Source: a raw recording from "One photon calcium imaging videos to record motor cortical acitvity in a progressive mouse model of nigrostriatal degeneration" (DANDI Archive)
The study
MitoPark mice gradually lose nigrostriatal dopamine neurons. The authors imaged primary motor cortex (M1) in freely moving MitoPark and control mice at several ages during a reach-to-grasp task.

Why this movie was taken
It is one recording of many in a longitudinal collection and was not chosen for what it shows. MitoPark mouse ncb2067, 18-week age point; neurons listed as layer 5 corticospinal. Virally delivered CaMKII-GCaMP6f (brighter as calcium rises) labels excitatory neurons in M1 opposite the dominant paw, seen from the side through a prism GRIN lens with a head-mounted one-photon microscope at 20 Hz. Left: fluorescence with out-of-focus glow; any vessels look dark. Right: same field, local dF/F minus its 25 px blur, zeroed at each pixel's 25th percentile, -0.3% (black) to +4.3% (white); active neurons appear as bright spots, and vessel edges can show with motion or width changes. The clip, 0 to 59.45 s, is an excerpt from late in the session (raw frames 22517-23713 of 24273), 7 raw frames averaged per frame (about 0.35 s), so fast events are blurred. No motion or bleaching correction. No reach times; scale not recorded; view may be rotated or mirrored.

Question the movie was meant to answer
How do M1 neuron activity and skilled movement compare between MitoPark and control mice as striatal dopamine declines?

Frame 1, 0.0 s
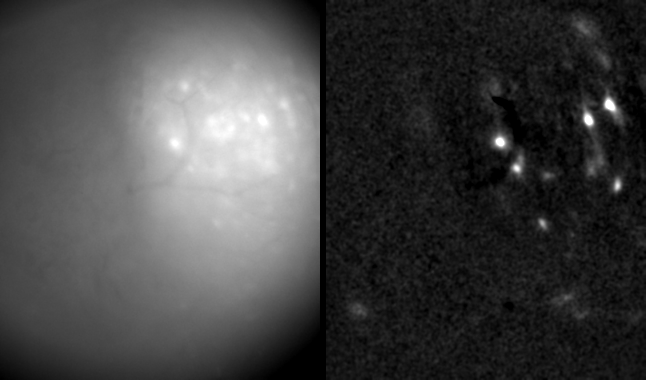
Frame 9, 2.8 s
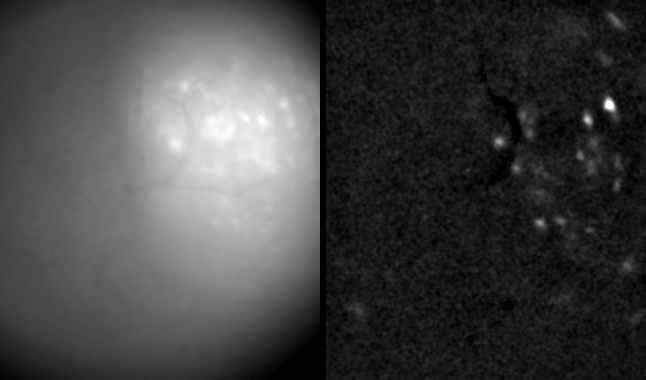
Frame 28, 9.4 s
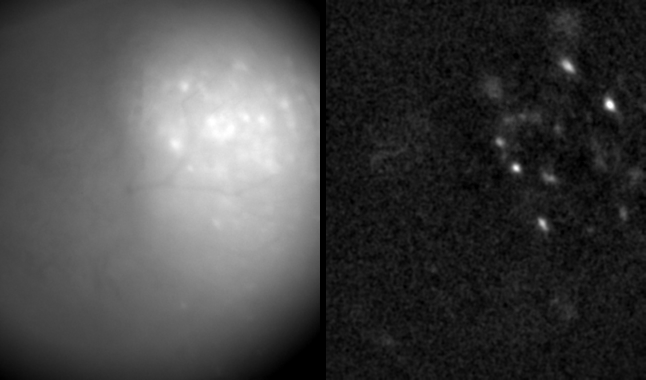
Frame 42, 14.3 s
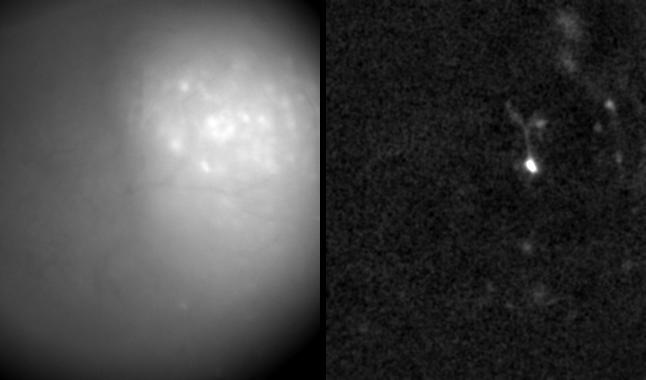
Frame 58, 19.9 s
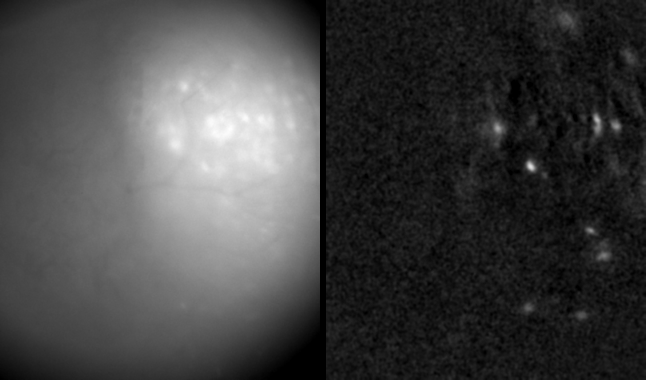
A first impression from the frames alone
A dark column extends, persists for about 8 s, then clears as a front along one vessel. Seen: the band is strongly dark from 0 s, lengthens into the upper limb, then clears from the upper limb toward the lower branch at about 8-9 s while the neighbouring vessel is unchanged. Established: red cells absorb light, and capillary stalls occur spontaneously in healthy mice. Inference: a stalled or slow red-cell column was released. Such events may be recoverable from ordinary miniscope GCaMP data without any vascular dye, and motor-circuit oxygenation in MitoPark mice would then be testable from existing files.

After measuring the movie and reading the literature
Red-cell column drains from one brain capillary
In one mouse motor-cortex calcium movie, one capillary branch stayed dark for at least 9 seconds, then cleared from its far end towards its junction in about 1.3 seconds and stayed clear for the remaining 50 seconds, as if a slow column of red blood cells drained out and was not replaced.

What cannot be tested comes first: red-cell velocity during the dark phase, whether the lumen stays open afterwards, and the true scale. The raw 20 Hz file or a plasma dye is needed, so any cause is inference.

What is seen is one event in one limb, in 1 of 6 one-minute clips. The limb's shadow in raw fluorescence falls from about -1.9% to zero; at most about 5% remains, and it stays gone for 50 s. The clearing is ordered. Crossing times run from frame 23.4 at 22 px to 27.05 at 62 px, and a simultaneous change is rejected by simulation at three flank distances, also when the stretch beside a brightening patch is left out. The neighbouring vessel and the other feeder at the junction stay steady, and there is no motion jump. The reader's refutation test thus failed to refute the limb front.

Some measurements went the other way. The trunk lightened only partly and all at once, nominally just before the tail reached the junction, so 'a front along the vessel' holds for the upper limb only. The early lengthening barely exceeds off-vessel controls. Later trunk steps may owe something to a firing neuron and to drift.

Red cells are the natural absorber. The tail moved at about 32-44 px/s; with cell bodies as a rough ruler that is tens of micrometres per second, slow for a capillary, so the column was probably sluggish or stopped. But a released stall should leave some shadow once ordinary flow returns. The blank limb is better explained by the last cells draining with none following: supply cut off, or plasma only. Release into fast, cell-poor flow, and constriction, remain open.

A segment search found this limb without being told where it was (SNR 19.3). All 10 other sites it flagged, one in this movie and nine elsewhere, proved on inspection to be neurons changing brightness. So 0 of 5 other movies repeat it, and nothing can be said about MitoPark against control mice.

Averaging seven frames cannot create this order but limits timing; the excerpt hides the start; the right panel's zeroing exaggerates the trunk band.

The source preprint, keyword-searched, shows no vascular analysis. The nearest paper opened, PMC12340613, reports spontaneous capillary stalls in awake mice. What is left is one dye-free example with its clearing resolved and no visible refilling: a new case of a known kind.

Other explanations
Focus, pressure or motion: predicts simultaneous change and changed neighbours; both fail. About 2%. The trunk's simultaneous change alone would fit this, but the feeder at the same junction is steady.
Capillary constriction or collapse expelling the cells: the wall is unseen, so not excluded for the limb; a change over about a second would be fast for pericytes (established knowledge). About 6%.
Calcium signal from neurons or neurites: active somata near the trunk and a bright patch near 27-46 px do contaminate those stretches; the limb front survives leaving 27-46 px out. About 2%.
Percentile zeroing of the right panel: exaggerates the trunk band, but the limb vanishes in the raw panel too.
Opposite polarity (dark = ordinary filling, clear = obstructed or cell-free): not excluded, and overlaps with the favoured reading.

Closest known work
Nearest opened: PMC12340613 (passages): spontaneous, mostly brief capillary stalls in awake mice (32 stalls among 216 capillaries). Same: transient single-capillary red-cell interruption in cortex. Differs: plasma phosphor, two-photon point measurements, head-fixed, no clearing front. Left as new: one dye-free example, in a freely moving mouse's GCaMP file, with the clearing resolved along the limb and no visible refilling.
PMC6750893 (passages): fluctuating red-cell distribution at capillary bifurcations, simulated and measured; no seconds-long filled-to-empty event in the passages read.
PMC6327063 (passages): head-mounted GCaMP plus haemoglobin-absorption microscope, red-cell flux in ear vessels; dedicated light channels.
PMC9204343 (passages): microsphere-plugged capillaries recanalise; not seen in real time.
PMC6501506 (Erdener et al. 2019, stalling capillary segments): tried, not available; probably the closest on stall dynamics, not checked.

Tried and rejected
Fixed-flank kymographs were replaced by a ridge-tracked path. A ridge-step detector and an oriented-line detector did not single out the known event, so their negatives were discarded; the segment-loss detector passed its positive control and its hits were inspected. My earlier idea of stepwise trunk haematocrit at frames 41 and 110 was dropped as insecure. A front through the trunk was tested and not found. The 14-week clip of the same mouse is framed differently, so ordinary filling of this limb could not be checked. Averaging and excerpting: averaging 7 raw frames and resizing cannot create an ordered front over about 3.6 averaged frames, but the core of the limb (47-62 px) crosses in about 1.2 frames, so times there rest on interpolation; averaging also hides movement within the dark column. The excerpt begins in the dark phase, so its start and duration are unknown.

